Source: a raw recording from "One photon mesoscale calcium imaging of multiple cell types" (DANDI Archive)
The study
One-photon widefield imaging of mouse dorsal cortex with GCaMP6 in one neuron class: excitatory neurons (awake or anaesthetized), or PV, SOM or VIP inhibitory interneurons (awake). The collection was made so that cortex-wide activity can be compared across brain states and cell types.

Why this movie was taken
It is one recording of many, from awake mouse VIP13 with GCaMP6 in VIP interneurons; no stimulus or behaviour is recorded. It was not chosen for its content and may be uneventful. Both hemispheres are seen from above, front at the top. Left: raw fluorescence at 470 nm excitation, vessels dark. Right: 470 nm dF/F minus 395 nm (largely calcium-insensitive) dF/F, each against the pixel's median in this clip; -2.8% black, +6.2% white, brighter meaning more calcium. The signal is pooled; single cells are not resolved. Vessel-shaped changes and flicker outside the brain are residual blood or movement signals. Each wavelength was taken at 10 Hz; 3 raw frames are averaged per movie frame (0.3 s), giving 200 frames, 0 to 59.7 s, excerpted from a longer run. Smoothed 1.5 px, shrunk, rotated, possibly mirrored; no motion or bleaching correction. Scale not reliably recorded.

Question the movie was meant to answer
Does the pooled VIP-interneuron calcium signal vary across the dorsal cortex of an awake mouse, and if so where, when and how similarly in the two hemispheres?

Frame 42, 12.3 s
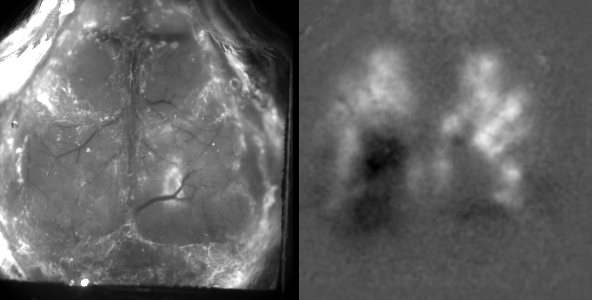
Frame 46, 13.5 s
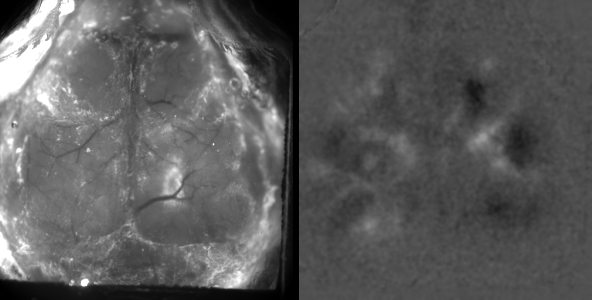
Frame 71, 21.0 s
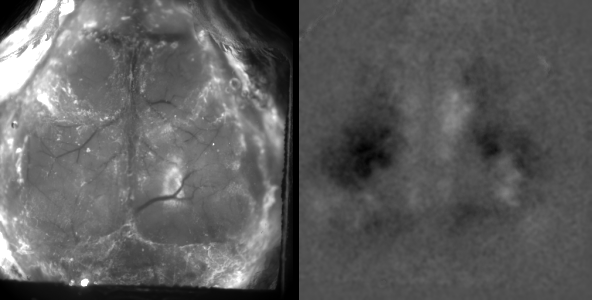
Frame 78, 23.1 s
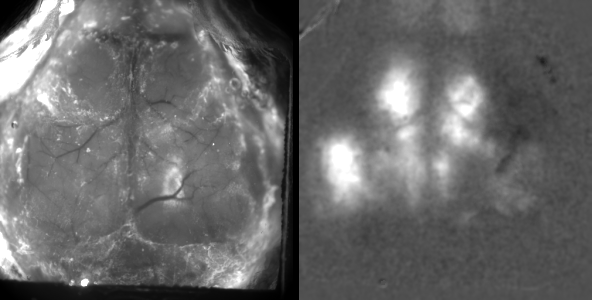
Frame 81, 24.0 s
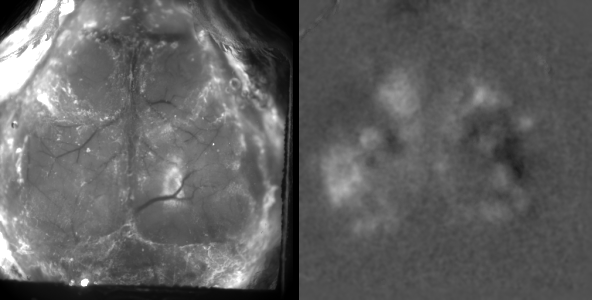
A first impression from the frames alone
A recurring 'medial on, frontal-lateral off' VIP state, not a single episode. Seen: paired foci beside the midline brighten at nearly the same sites at about 8.4, 15.3-16.8, 28.8, 35.7 and 48.9-49.2 s. Each time, frontal and/or lateral cortex next to them is below its median, usually more deeply in the vessel-bearing hemisphere. The reverse state (oblique frontal-lateral bands bright, medial cortex neutral or low) appears at 27.0, 43.2-44.1 and 51.3 s. My summary called the opposition an episode because the whole-clip correlation was weakly positive. Five sightings suggest instead a discrete state that a whole-clip correlation dilutes with bouts in which everything rises. Established: VIP cells receive long-range cortical and cholinergic input and mainly inhibit SOM cells. Inference: two competing disinhibition maps, perhaps limb/trunk against orofacial/whisker cortex, or a VIP version of a medial (default-mode-like) against lateral cortical network.

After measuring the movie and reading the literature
Midline-on, side-off VIP frames match chance overlap
In one minute from one awake mouse, VIP inhibitory cells near the midline were sometimes bright while frontal-lateral VIP cells were dim, but this happened no more often than expected from two weakly related fluctuating signals, so it is not evidence of a special brain state.

Not possible here: the needed test, clustering the full run with film of limbs and face. This is one minute, and the frame-count test can miss weak antagonism.

What is seen. Three of five cited episodes are clear: at 28.8, 35.7 and 48.9-49.2 s, medial VIP signals rise about 2% in both hemispheres while frontal-lateral signals fall 0.9-2.0% below median. The other cited times are weak or one-sided, though bilateral bouts occur nearby at 15.6 and about 18 s. The 470 nm signal alone agrees, so reference subtraction did not create the strong events. The proposed mirror state fails at 43-44 s, where medial cortex is also up, and at 51.3 s.

Does one side's rise go with the other's fall? Mostly not. Medial and frontal-lateral signals are weakly positively correlated (0.24, bootstrap 0.04-0.40). Medial-on/lateral-off frames number 30 against 32.5 expected by time-shifting, and reverse frames 19 against 30.9. Of 12 independently picked medial peaks, 4 fall in the lowest quarter of lateral activity against 3 expected. Opposition appears only after removing the cortex-wide mean (-0.52), a refutation condition the first reader set.

What speaks for the first reader. At the cited frames the lateral signal is at its 2nd-15th percentile, so the dips are genuinely low. Five of 12 medial peaks have lateral below -0.7% against 3.2 expected (p 0.16). Lateral signal is slightly negative just after medial peaks (not tested against a null). Frames cluster more than surrogates predict, although the clusters are frontal bursts against everything else. A weak or rare antagonism remains possible; a discrete state is not shown.

Other movies. VIP15 has similar-looking frames but fewer coincidences than expected (4 vs 13.3). VIP09, SOM10 and two anaesthetised excitatory mice have none above chance. So 0 of 6 movies show above-chance opposition. Weak medial-lateral coupling appears in 2 of 3 VIP clips, but the difference from VIP09 is within overlapping intervals, and the pair is not exceptional for its separation. Two separate systems is therefore a suggestion.

The display zero is this excerpt's median, so 'off' means low for this minute, not suppressed. Averaging and scatter would tend to inflate positive correlations (inference).

Nearest opened paper: PMC10592480, where bilateral anterior lateral frontal cortex decorrelates from posterior cortex at rest in jRGECO1a mice. What is left is a possible VIP counterpart. Limb versus orofacial maps, default-mode analogy and disinhibition are all untested.

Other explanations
1. Discrete or weak antagonistic state. For: five bilateral bouts; template r 0.78 and 0.64 at two bouts not used to build it; measurements listed against the main explanation. Against: counts at chance, positive raw correlation. The frame-count test found injected antagonism of 0.5 (p 0.03) and 0.8 (p 0.01) at the 25% threshold but missed 0.3 (p 0.19); at the 33% threshold it missed even 0.8 (p 0.07). It is therefore low-powered and cannot exclude a weak or rare state. About 0.15.
2. 395 nm subtraction or blood. Same statistics in 470 nm alone; small, uniform 395 nm signal. About 0.03 for the strong events; it does determine the sign at 51.3 s.
3. Motion or display. No duplicate frames, under 0.2% of pixels clipped, smooth areal shapes. About 0.02.

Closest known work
Nearest: PMC10592480 (opened). Awake Thy1-jRGECO1a mice; the anterior lateral frontal cortex fluctuates strongly and bilaterally at rest and decorrelates from posterior cortex. Same: bilateral frontal-lateral signal partly independent of the rest. Differs: not VIP, behaviour and pupil measured, five mice, long recordings. Left as new: only that weak medial-lateral coupling also appears in pooled VIP signals, in 2 of 3 clips.
PMC11116703 (passages opened): group ICA, lower correlation between components in awake mice. Same: separable components. Differs: no VIP data in passages read.
PMC9683790 (passages opened): VIP cells recruited across dorsal cortex by reward and punishment. Differs: task-evoked two-photon, no simultaneous spontaneous map.
PMC10174627 (passages opened): ICA method for widefield calcium.
PMC3928052 (Mohajerani 2013): unavailable, lead only.

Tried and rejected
Discrete state by clustering: raw silhouettes inside or just above surrogate range, mean-removed k=2 above it, k=3-5 inside it; clusters are frontal bursts vs the rest.
Coincidence at 25% and 33% thresholds, raw and high-passed: p 0.32-0.81. Posterior medial focus alone: r 0.11, p 0.38; anterior focus: r 0.41, p 0.98.
My first draft called these two mostly independent systems and said an idle region simply looks off about half the time. A check made me withdraw both as stated: the dips lie in the lowest sixth of the lateral trace, and the weak coupling is not unusual enough to prove two systems.
Lag: r 0.28 with medial one frame (0.3 s) later vs 0.24 at zero; too small, driven by few bouts.
Projection and excerpting: pooled one-photon signal, 0.3 s averaging, 1.5 px smoothing and scatter would tend to raise correlations between regions (inference) and could hide local opposition. The zero line is the median of this 60 s excerpt, so a different excerpt could change which frames count as 'off'; correlations do not depend on that zero. The full run (2089 raw frames) could not be tested.

